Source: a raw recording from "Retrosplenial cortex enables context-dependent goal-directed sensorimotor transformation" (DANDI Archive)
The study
Thirsty head-fixed mice learn to lick for water within 1 s of a brief single-whisker deflection, but only during one of two alternating background noises; licking after a tone is always rewarded. The authors image left dorsal cortex to ask how context changes activity flow from sensation to movement.

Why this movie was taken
One of many control recordings. Widefield fluorescence through the cleared skull of an awake female; single cells are not resolved. The marker is inferred to be tdTomato (the file says jRGECO1a), so brightness reflects blood, movement or stray light, not calcium. One dF/F panel, black -7.0% to white +9.4%, minus each pixel's 25th percentile; no haemodynamic, motion or bleaching correction. Anterior right, lateral up, midline along the bottom; top right corner is outside the brain. Frames average 15 raw frames (0.15 s), 0-29.85 s; pixels 27.8 µm, enlarged 2x. Brown noise (whisker rewarded). Whisker deflection 2.9 s, first lick ~3.8 s; tones 11.6 and 20.5 s, first licks ~11.9 and ~20.8 s; water each time. Other movements are not listed. Approximate positions (x, y %): whisker S1 (36,42), tongue/jaw M1 (74,52), retrosplenial (43,90).

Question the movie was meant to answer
What brightness changes, if any, occur without a calcium indicator, and where and when relative to stimuli and licks?

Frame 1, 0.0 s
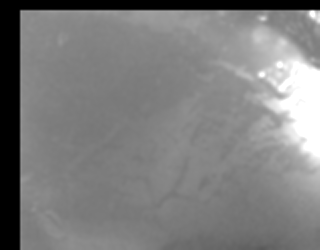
This is the left dorsal cortex of an awake, thirsty mouse, seen through cleared skull. Whisker S1 normally receives whisker touch through the thalamus, tongue/jaw motor cortex helps drive licking, and retrosplenial cortex lies along the midline. Here neurons probably carry tdTomato, whose fluorescence does not follow calcium, so their firing cannot directly brighten the tissue. Firing can still act through blood: in other cortical imaging, active neurons dilate arterioles within about a second, and the extra haemoglobin absorbs light and darkens the tissue over seconds. Licking can also shift the brain or change stray light. The recording tests how much of an apparent sensory-to-motor response such routes could produce.

No stimulus has come yet, and the cortex is nearly uniform and close to its low-percentile baseline, with no distinct patch over whisker S1 or tongue/jaw M1. Branching surface vessels between these areas and the midline are slightly darker than the tissue around them, which fits a little more blood in them or a small displacement. The anterior-lateral edge already exceeds the top of the scale, far more than blood volume would readily explain; stray light or a movement there, perhaps of the face, is likelier. The animal may therefore not be fully still, though one frame cannot show movement.

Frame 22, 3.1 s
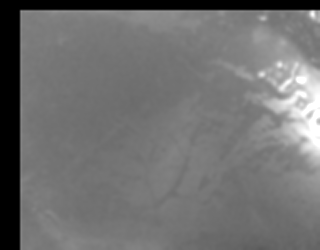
About 0.2 s after the whisker deflection, whisker S1 shows no local brightening or darkening. In calcium imaging of mouse barrel cortex, the thalamic volley produces a signal within about 100 ms, so neurons here may well have fired without being reported, as expected for tdTomato. A blood response would also still be too early to see.

The changes that do appear began before the stimulus. The cortex as a whole is slightly darker than at the start, mostly before the deflection, which suggests a shared drift in blood volume or light. The branching vessels toward the midline stood out most at 2.1-2.7 s and have faded again, perhaps through spontaneous changes in vessel calibre or slight tissue movement.

The anterior-lateral edge dimmed, rebrightened by 2.1-2.7 s and dimmed again, while its fine structures stayed in place. Varying stray light, perhaps from face movements, fits this better than a large brain shift, and licking has not begun.

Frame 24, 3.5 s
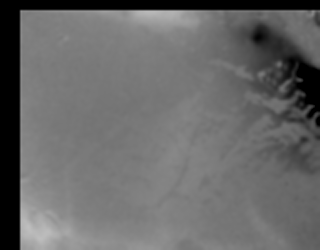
The mouse is probably beginning the facial and jaw movements that lead into its first lick, about 0.3 s away, although the face itself is not in view. The anterior-lateral edge is clearly dimmer by 3.3 s, and by 3.5 s much of its outer strip has fallen from near the top of the scale to below its bottom, while its fine structures stay in place. Blood volume rarely changes so much so fast, and the area outside the brain dims at the same moment, by about 1%, so changing stray light is likelier than a cortical response.

Most of the rest of the cortex brightens by only about 0.5%, but the lateral margin gains about 2% and the posterior-medial corner about 3%. Added haemoglobin would darken it, so this too is probably light or movement, though a fall in blood volume could contribute. Whisker S1 rises only as much as its surroundings, and tongue/jaw M1 dims slightly, as part of the shading that grades in from the edge. Brightening before a lick can therefore appear without calcium reporting, but it is strongest at the margins.

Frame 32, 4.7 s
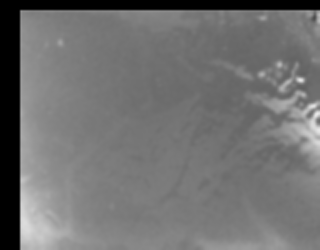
The mouse takes its first lick at about 3.8 s and is probably drinking through the rest of this interval, so jaw, tongue and head movement now dominate. The anterior-lateral edge is darkest at 3.6-3.8 s, recovers partly as licking starts, darkens again at 4.2-4.5 s and brightens by 4.7 s. Mice usually lick at 6-8 Hz, so each 0.15 s frame blends about one lick cycle, and these slower swings may follow posture.

The cortex as a whole dims by roughly 1% from 3.5 to 4.1 s, and its posterior-lateral corner by about 2%; whisker S1 dims no more than the cortex around it. Whisker-evoked blood inflow could contribute at this delay, but the dimming is broad, and by 4.7 s the posterior part has more than recovered, faster than such a response usually does. That last brightening takes in the edge, the posterior side and the area outside the brain within one frame, so it is probably light or movement. Small marks near the posterior margin turn dark during licking and bright at 4.7 s, perhaps because tissue or something lying at the margin shifts slightly. Tongue/jaw M1 shows no patch of its own.

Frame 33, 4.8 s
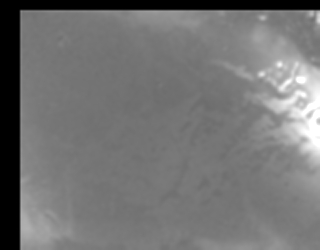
The mouse is probably still drinking, about 1 s after its first lick, and a change in jaw or head posture probably reverses the pattern seen just before licking. Within one 0.15 s frame the anterior-lateral edge brightens by about 5%, while the posterior-medial corner dims by about 2-3%. At 3.5 s each of these changed in the opposite direction. The area outside the brain barely changes in this frame, but it brightened with the edge one frame earlier. Because a non-brain area takes part and the edge's fine structures keep their positions, shifting stray light fits better than a sudden fall in blood volume. A small posterior-lateral spot also fades to a faint bright-dark pair, so slight local displacement may contribute.

Whisker S1 is now 1.9 s past the deflection, when blood-related darkening is often well developed in other cortical imaging, yet it matches its surroundings to within about 0.1%. Any such response here is therefore small or masked. Tongue/jaw M1 has no distinct patch either; the brightening nearby grades outward to the edge.

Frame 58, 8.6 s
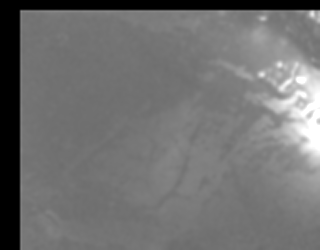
The cortical blood supply probably swings during this interval, about 2 to 5 s after the first lick. By 6.6 s most of the cortex has brightened by about 2%, and branching surface vessels toward the midline stand out brighter than the tissue. By 7.4 s the cortex has dropped back to about baseline or slightly below, with part of that vessel tree now darker than its surroundings. Less haemoglobin, or better-oxygenated blood draining through veins, would brighten vessels; refilling would darken them. The reversal runs along vessel lengths without paired bright-dark edges, favouring blood over displacement alone. However, the anterior-lateral edge also brightens and dims, so movement or stray light probably contributes, especially to the rapid fall.

Whisker S1 follows this broad change. At 8.6 s it lies within a slightly darker posterior-lateral region, not a patch of its own, and tongue/jaw M1 is not singled out either. The swing is therefore not specific to touch or licking areas, and whether drinking, arousal or spontaneous vessel activity caused it is unresolved.

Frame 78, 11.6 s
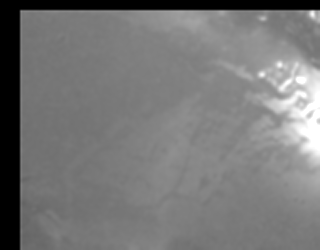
The cortical blood supply probably goes through another swing, before any tone response is possible. At 9.0 s the cortex is at its darkest in this interval and the branching vessels toward the midline stand out as dark lines, as expected if they hold more haemoglobin. By 10.1-10.5 s the tissue has brightened by roughly 1% and more than half of the dark vessel contrast is gone, with a posterior branch now slightly bright. By 11.4 s tissue and vessels have both eased partly back. Vessel contrast follows tissue brightness closely through the whole swing, as a shared fall and partial return of blood volume would produce.

Because a similar swing followed the first licks, spontaneous vessel fluctuation or arousal becomes a likelier cause than drinking alone, though unlisted movements could contribute. The brief flare of the anterior-lateral edge at 10.1 s, with its structures in place, is probably stray light or movement.

The lateral margin also brightens by 11.1 s. The tone is only beginning, so this precedes it, and neither whisker S1 nor tongue/jaw M1 shows its own patch.

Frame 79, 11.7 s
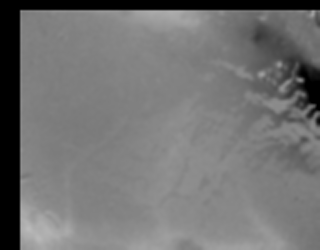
The mouse is probably starting the jaw and facial movements for its tone-triggered lick, about 0.2 s before the recorded first lick. Within one frame, the anterior-lateral edge falls by about 11%, with part of its outer rim now below the bottom of the scale, while the lateral margin and the posterior-medial corner brighten by about 1% and 4%. The area outside the brain dims slightly with the edge. The same pattern preceded the first lick after whisker deflection at 3.5 s, so it does not need whisker input and is more likely tied to lick preparation or a startle-like movement. The edge's fine structures stay in place, so changed stray light remains likelier than a large sideways shift or a blood response, for which 0.15 s is very short.

Most of the cortex brightens by less than 0.5%, rising to 1-2% in a band along the midline that reaches the retrosplenial region. Whisker S1 brightens no more than its surroundings, and tongue/jaw M1 dims within the shading that grades in from the edge. Without calcium reporting, a midline or posterior-medial signal can thus still appear just before a lick.

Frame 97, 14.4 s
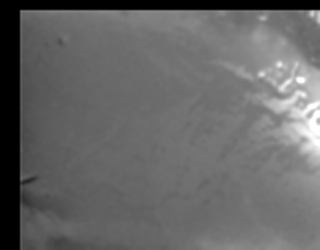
The mouse is probably drinking and holding the posture it adopted at lick onset, then releasing it about 2 s after the first lick. The anterior-lateral edge recovers a little at 12.2-12.3 s and then deepens until 13.5 s; by 14.0 s it has turned bright. The area outside the brain brightens with it, while the posterior-medial corner has dimmed. As at 4.8 s, this looks like movement or stray light, perhaps as licking ends, though later licks are not listed.

The cortex dims by about 2% by 12.6 s, and its posterior-lateral corner by about 4%, part of which returns by 13.1 s; whisker S1 dims no more than the cortex around it. Broad dimming also followed the whisker-triggered lick, but no whisker was deflected here, which weakens whisker-evoked blood inflow as its cause. As the edge reverses, the whole cortex brightens by about 1% until 14.1 s and loses it again by 14.4 s, too briefly for a typical blood response. Neither whisker S1 nor tongue/jaw M1 forms its own patch.

One midline-directed vessel is darkest at 12.6 s while a posterior branch is bright. Both fade largely when the edge reverses, so displacement or light may contribute more to vessel contrast than I suggested at 8.6 s.

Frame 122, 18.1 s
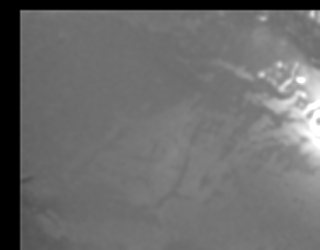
The cortical blood supply probably shifts again as the mouse settles, about 3 to 6 s after its tone-triggered lick. The tissue is darkest at about 14.9 s, brightens by roughly 1.5% by 15.6 s, falls back by nearly 1% by 16.4 s and then varies within about half a percent of baseline. The midline-directed vessel is faint at 15.0-15.6 s, with its medial part slightly bright, then turns dark along its length by 17.0 s and stays dark. From 15.6 to 16.8 s vessel and tissue darken together, as added haemoglobin would make them do. Before and after that they part ways: the vessel is faint while the tissue is at its darkest, and it stays dark as the tissue regains up to about 0.7% by 17.4 s. Either the tissue minimum is partly light or movement, or this vessel and the capillary bed fill on different schedules.

The dark streak near the posterior margin weakens by about half by 16.2 s and then holds. Because it changes little as the vessel darkens further, blood regains support over displacement here.

The anterior-lateral edge flares at 15.0-15.6 s and dims gradually, probably with posture or stray light. Neither whisker S1 nor tongue/jaw M1 forms a patch.

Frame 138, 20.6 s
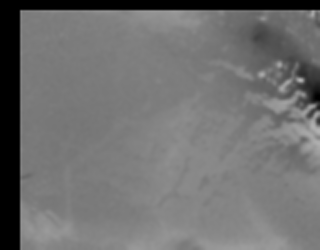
The mouse is probably starting the jaw and facial movements for its third lick response, about 0.1 s after the second tone and 0.2 s before the recorded lick. The anterior-lateral edge is still bright in the frame beginning at 20.4 s, but in the next one, just after the tone, it has fallen by about 8% and its outer rim and lateral part are dark, while the lateral margin, midline band and posterior-medial corner brighten. This now precedes all three listed first licks, one whisker-triggered and two tone-triggered, which strengthens a link to movement. The edge's fine structures keep their places, so altered stray light or a slight tilt remains likelier than blood. So short a delay would also suit a startle-like movement.

An earlier change is separate. Between 18.9 and 19.4 s the cortex brightens by about 0.6% and the dark midline-directed vessel fades, before the tone. Falling blood volume is plausible, because vessel and tissue change together, but the posterior dark streak fades too, so slight displacement may contribute.

Neither whisker S1 nor tongue/jaw M1 forms a patch, whereas the midline and posterior-medial signal recurs without calcium reporting.

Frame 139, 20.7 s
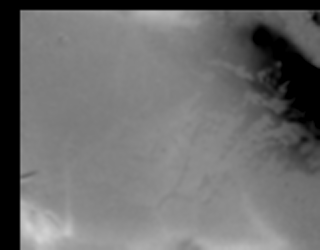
The mouse is probably completing the jaw, face or head movement that brings its tongue to the spout, with the recorded lick due at about 20.8 s. The dark front that began at the lateral part and outer rim of the anterior-lateral edge now takes in most of the outer strip, which falls below the bottom of the scale. The posterior-medial corner meanwhile brightens by about 3% and the lateral margin by about 1%, while the area outside the brain dims slightly. The change builds over two frames, as a developing posture change would.

Spots and vessels across central cortex do not shift measurably, so this movement probably redirects or blocks light more than it displaces the brain. Only marks at the margins change shape: the dark streak at the posterior margin lengthens, a posterior-lateral spot gains a faint bright-dark pair, and structures along the edge change appearance while staying roughly in place. Slight local tilt may contribute there. Vessels near the posterior and anterior ends of the midline also look briefly brighter, as added light would make dim places do.

The rest of the cortex brightens by about 0.5%, and the midline-directed vessel keeps its faint dark line, giving no sign of a fast blood change. Whisker S1 has no patch, and the shading near tongue/jaw M1 grades in from the edge.

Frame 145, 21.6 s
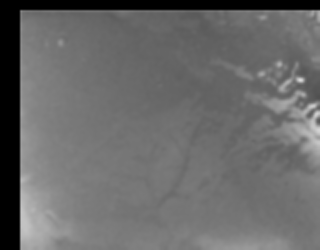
The mouse is probably drinking, up to about 0.8 s after its recorded lick, and its jaw or head posture relaxes in steps. The anterior-lateral edge recovers partly by 21.0 s, darkens again until 21.3 s, then brightens by 21.6 s. The posterior-medial corner loses more than half of its brightness by 21.0 s but has regained most of it by 21.6 s, so edge and corner finally brighten together, with the area outside the brain. Between 21.3 and 21.6 s the dark posterior streak fades and a bright mark appears beside it, as slight displacement at the margin would make them do.

The cortex dims by about 1%, mostly between 20.7 and 21.0 s, and stays dim except at its posterior side. Broad dimming now follows all three listed first licks, so it does not need whisker input. Its speed favours movement or light at first, though blood inflow may help sustain it.

The midline-directed vessel darkens relative to the tissue by 21.3 s and remains dark through the streak's change, which supports added or less oxygenated blood there. Neither whisker S1 nor tongue/jaw M1 forms a patch.

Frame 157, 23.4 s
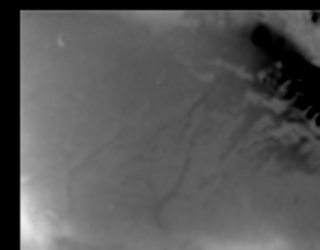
The mouse probably shifts posture again while drinking, about 2 s after its third first lick, as blood volume also rises. By 22.2 s the cortex has brightened by roughly 1-2% and its posterior side by nearly 4%, and the anterior-lateral edge, the posterior-medial corner and the area outside the brain are bright together. The edge then falls below the bottom of the scale along much of its strip between 22.5 and 23.1 s. Unlike before the licks, the lateral margin dims as well and the posterior-medial corner stays bright without a clear rise; the area outside the brain dims, as it did then. The edge can thus darken with no listed stimulus or first lick and with a different pattern elsewhere, so its darkening marks movement or posture rather than lick preparation alone. A posterior-lateral spot becomes a bright-dark pair, supporting slight displacement.

The cortex dims by about 3% from 22.5 to 23.4 s. The midline-directed vessel, faint at 22.2 s, darkens again, most at its lateral part, and a long posterior branch appears dark. Vessels and tissue darkening together fit added haemoglobin, with movement contributing. Whisker S1 has no patch, and the shading near tongue/jaw M1 grades in from the edge.

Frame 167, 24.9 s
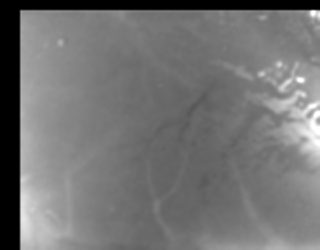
Draining veins probably now receive better-oxygenated blood, about 3 to 4 s after the third first lick. Between 23.4 and 24.4 s, vessel segments nearest the midline turn from dark to bright: the stem toward the midline, its joining branch, the long posterior branch and, from faintly bright, a more anterior vessel. The medial part of the midline-directed vessel follows by 24.9 s. They join toward the midline, as veins draining to the sagittal sinus do, and deoxyhaemoglobin absorbs red light strongly, so oxygenation would brighten them. Lower venous blood volume is an alternative.

The lateral part of the midline-directed vessel stays dark, deepest near 24.3 s, and branches toward the midline, as a dilated artery might. I treated this tree as one vessel, but it may contain both types.

The anterior-lateral edge briefly recovers, is darkest at 24.1 s, then flips to bright by 24.9 s. This time the area outside the brain and the posterior-medial corner brighten with it, so edge and corner do not always oppose each other; posture or light probably changes the whole field. Vessel brightness grows before and through this flip, favouring blood, whereas the cortex's simultaneous 1-2% brightening may be movement or light. Whisker S1 and tongue/jaw M1 form no patch.

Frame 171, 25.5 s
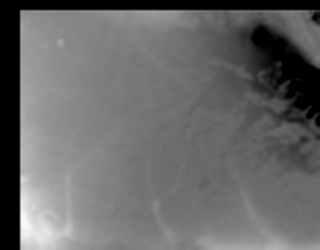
The mouse probably makes another jaw, face or head movement, nearly 5 s after its third first lick and with no stimulus or first lick listed here. The anterior-lateral edge stays bright until 25.2 s, starts to fall by 25.4 s and is below the bottom of the scale along much of its outer strip by 25.5 s, with its fine structures in place. The lateral margin and midline band brighten, and the posterior-medial corner peaks at 25.4 s, while the area outside the brain dims with the edge. This two-frame sequence closely resembles the one at 20.6-20.7 s, so the pattern marks a recurring movement, possibly an unlisted lick, and not the stimulus.

Blood changes on a different schedule. The dark lateral vessel already fades by 25.2 s, before the edge falls, as a dilated artery returning to its resting calibre would, while the bright vein-like segments toward the midline persist. Less arterial blood may contribute to the cortex's brightening of just under 1% up to 25.4 s, but movement or light probably adds to it. Whisker S1 and tongue/jaw M1 form no patch.

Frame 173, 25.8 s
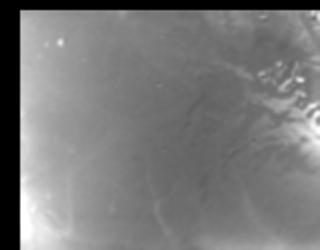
The mouse probably ends the movement begun at 25.4 s and moves into another posture rather than simply back to the earlier one. The anterior-lateral edge starts recovering at 25.6 s and is bright along much of its medial part by 25.8 s, with its fine structures in place. The lateral margin fades, but the posterior-medial corner brightens with the edge and the area outside the brain, as at 24.9 s, whereas it had dimmed when the edge recovered at 4.8 and 14.0 s. More than one movement or light source therefore probably contributes.

Small posterior-lateral spots brighten or appear between 25.6 and 25.8 s, as a slight tilt or focus change would make them do. The vein-like segments fade over the same steps, most clearly the long posterior branch and the anterior vessel, which lose about a third of their contrast. Oxygenation rarely falls this fast, so movement shapes vessel contrast more than I allowed at 24.9 s.

The posterior side brightens by about 1-2%, while central cortex changes by less than 0.5%, without a patch over whisker S1 or tongue/jaw M1.

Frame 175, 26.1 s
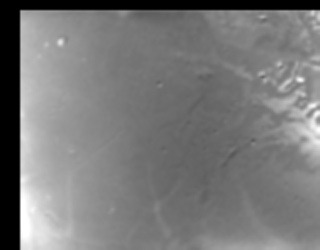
The brain surface probably shifts or tilts slightly as the mouse settles into the posture it reached at 25.8 s. The cortex barely changes at 25.9 s, apart from slight darkening at the lateral margin. At 26.1 s, small spots in several regions gain a dark side: the brightest posterior-lateral spot, one in mid-cortex and one by the anterior-lateral edge. In the same step, a short vessel segment just medial to tongue/jaw M1 darkens and sharpens, and a small dark mark appears further laterally. Such bright-dark pairing across separate structures fits displacement or a focus change; sudden vessel filling would not pair the spots.

The anterior-lateral edge and posterior-medial corner both stay bright, so tissue position can change without the large edge flip. The posterior side and lateral margin dim slightly, while the midline-directed vessel remains faintly bright, leaving some room for a blood contribution. The dark vessel segment is too narrow to count as a motor cortex response, and whisker S1 forms no patch.

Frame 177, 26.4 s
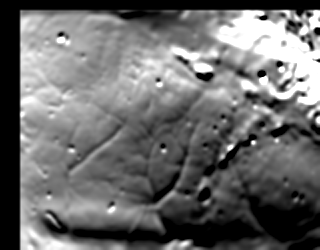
The mouse probably makes its largest body or head movement so far, carrying the cortex laterally beneath the camera, with no listed stimulus or first lick here. Across the field, small spots split into a dark lateral and a bright medial side, at about 40% of full strength at 26.3 s and fully by 26.4 s, so the shift takes no more than about 0.3 s. The posterior vessel and the midline-directed branch gain the same paired edges. Vessels normally look dark because haemoglobin absorbs light, so this polarity implies a mainly lateral shift; a blood response would not give separate structures one direction.

The lateral part of the anterior-lateral edge rises above the top of the scale, while its outer rim changes little and the area outside the brain breaks into bright and dark marks without a lasting overall change. Much of anterior-medial cortex falls below the scale. Tilt or changed light probably adds to the shift.

False signals now cross functional areas: retrosplenial cortex darkens by about 3% within a dark band, dark vessel segments run past tongue/jaw M1, and broad brightening extends from the lateral side over whisker S1, which rises by about 1%. The changes at 26.1 s now look like the start of this movement, not settling.

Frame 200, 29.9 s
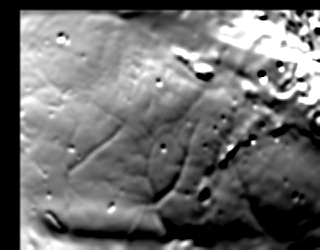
The mouse's head, or its mount relative to the camera, probably stays in the new position reached at 26.4 s. For 3.5 s the spots and vessels keep the same dark lateral and bright medial sides with no measurable drift, and structures at the anterior-lateral edge share this polarity. A brain pulled by licking or posture would usually drift back, so a lasting shift of the whole head is likelier than the transient movement I implied at 26.4 s.

The anterior-lateral edge still varies: it dims slightly at 27.0 s, is brightest from about 28.2 to 29.1 s and darkens at its anterior rim by 29.9 s while the shift holds. Face movement or stray light can thus act without further displacement.

The earlier 1-2% cortical swings are not evident, and the paired edges now hide any vessel response. Whisker S1 and tongue/jaw M1 form no patch. Across this recording, the brightness changes without calcium reporting are broad, marginal or along vessels, and several accompany licking.

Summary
In this mouse, neurons probably carry tdTomato, so firing cannot brighten the cortex directly; blood, tissue movement and stray light can. Whisker deflection at 2.9 s evoked no patch over whisker S1, which stayed within about 0.1% of its surroundings. Just before each listed first lick (3.5, 11.7, 20.6-20.7 s), the anterior-lateral edge darkened while the posterior-medial corner and lateral margin brightened; the area outside the brain dimmed slightly with the edge. Structures in central cortex did not shift measurably, so light altered by a jaw, face or head movement is likelier than brain displacement. A similar sequence at 25.4-25.5 s, and edge darkening without the lateral brightening at 22.5-23.1 s, had no listed event. The cortex dimmed by about 1, 2 and 1% after the three first licks. Slower swings of 1-2% at 4.8-11.4 s, in which vessel contrast followed tissue brightness, include one before any tone and probably reflect blood. The largest dimming, about 3%, came at 22.5-23.4 s. By 24.4-24.9 s, vein-like segments near the midline were bright while an artery-like segment was dark. From 26.1 to 26.4 s the cortex shifted, mainly laterally, and the resulting paired bright-dark edges persisted to 29.9 s, suggesting lasting displacement of the head or its mount.

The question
The movie answers partly. Brightness changes clearly occur without calcium reporting: broad 1-3% swings, larger changes at the margins, vessel contrast and strong displacement edges. No distinct patch forms over whisker S1 after deflection (3.1, 4.8 s) or over tongue/jaw M1 during licking; in a calcium-reporting mouse of the same dataset, whisker S1 rose by about 2.5% within 0.3 s of deflection. Marginal and posterior-medial changes precede the listed first licks by about 0.1-0.3 s, following the tones within about 0.2 s, and dimming follows. Movement-linked brightening of about 1% is also known for calcium-insensitive GFP in visual cortex at the start of locomotion (PMC12119086). Displacement at 26.4-29.9 s follows no listed event. With one whisker trial, two tone trials, one context and no recorded body movements, the movie cannot establish a typical time course, separate blood from movement, or exclude small responses that averaging would reveal.

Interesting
1. Neighbouring vessels took opposite contrast at 24.4-24.9 s. Bright segments joining toward the midline may be veins carrying better-oxygenated blood, and the dark lateral segment a dilated artery. Confidence is low to moderate, because some vein contrast fell quickly at 25.8 s as tissue moved. Two-wavelength reflectance with vessel-diameter imaging could test this.

2. One edge-and-corner pattern preceded licks after both whisker and tone, and recurred without a listed event. It also preceded both first licks in another recording of this mouse. It may mark a shared orofacial movement or posture that changes stray light. I am fairly confident that movement is involved, but not which one. Synchronised face video, a lick sensor and trials without licks could test this.

3. Tissue and vessel brightness moved together at 4.8-11.4 s but separated at 14.9-15.3 s, when tissue was dark and the midline-directed vessel faint, and at 17.0-18.1 s, when the vessel stayed dark as tissue partly recovered. Surface vessels and capillaries may follow different schedules, or light and movement may mask the tissue signal. Confidence is low. Pupil tracking with motion-corrected haemoglobin imaging in undisturbed rest could test this.

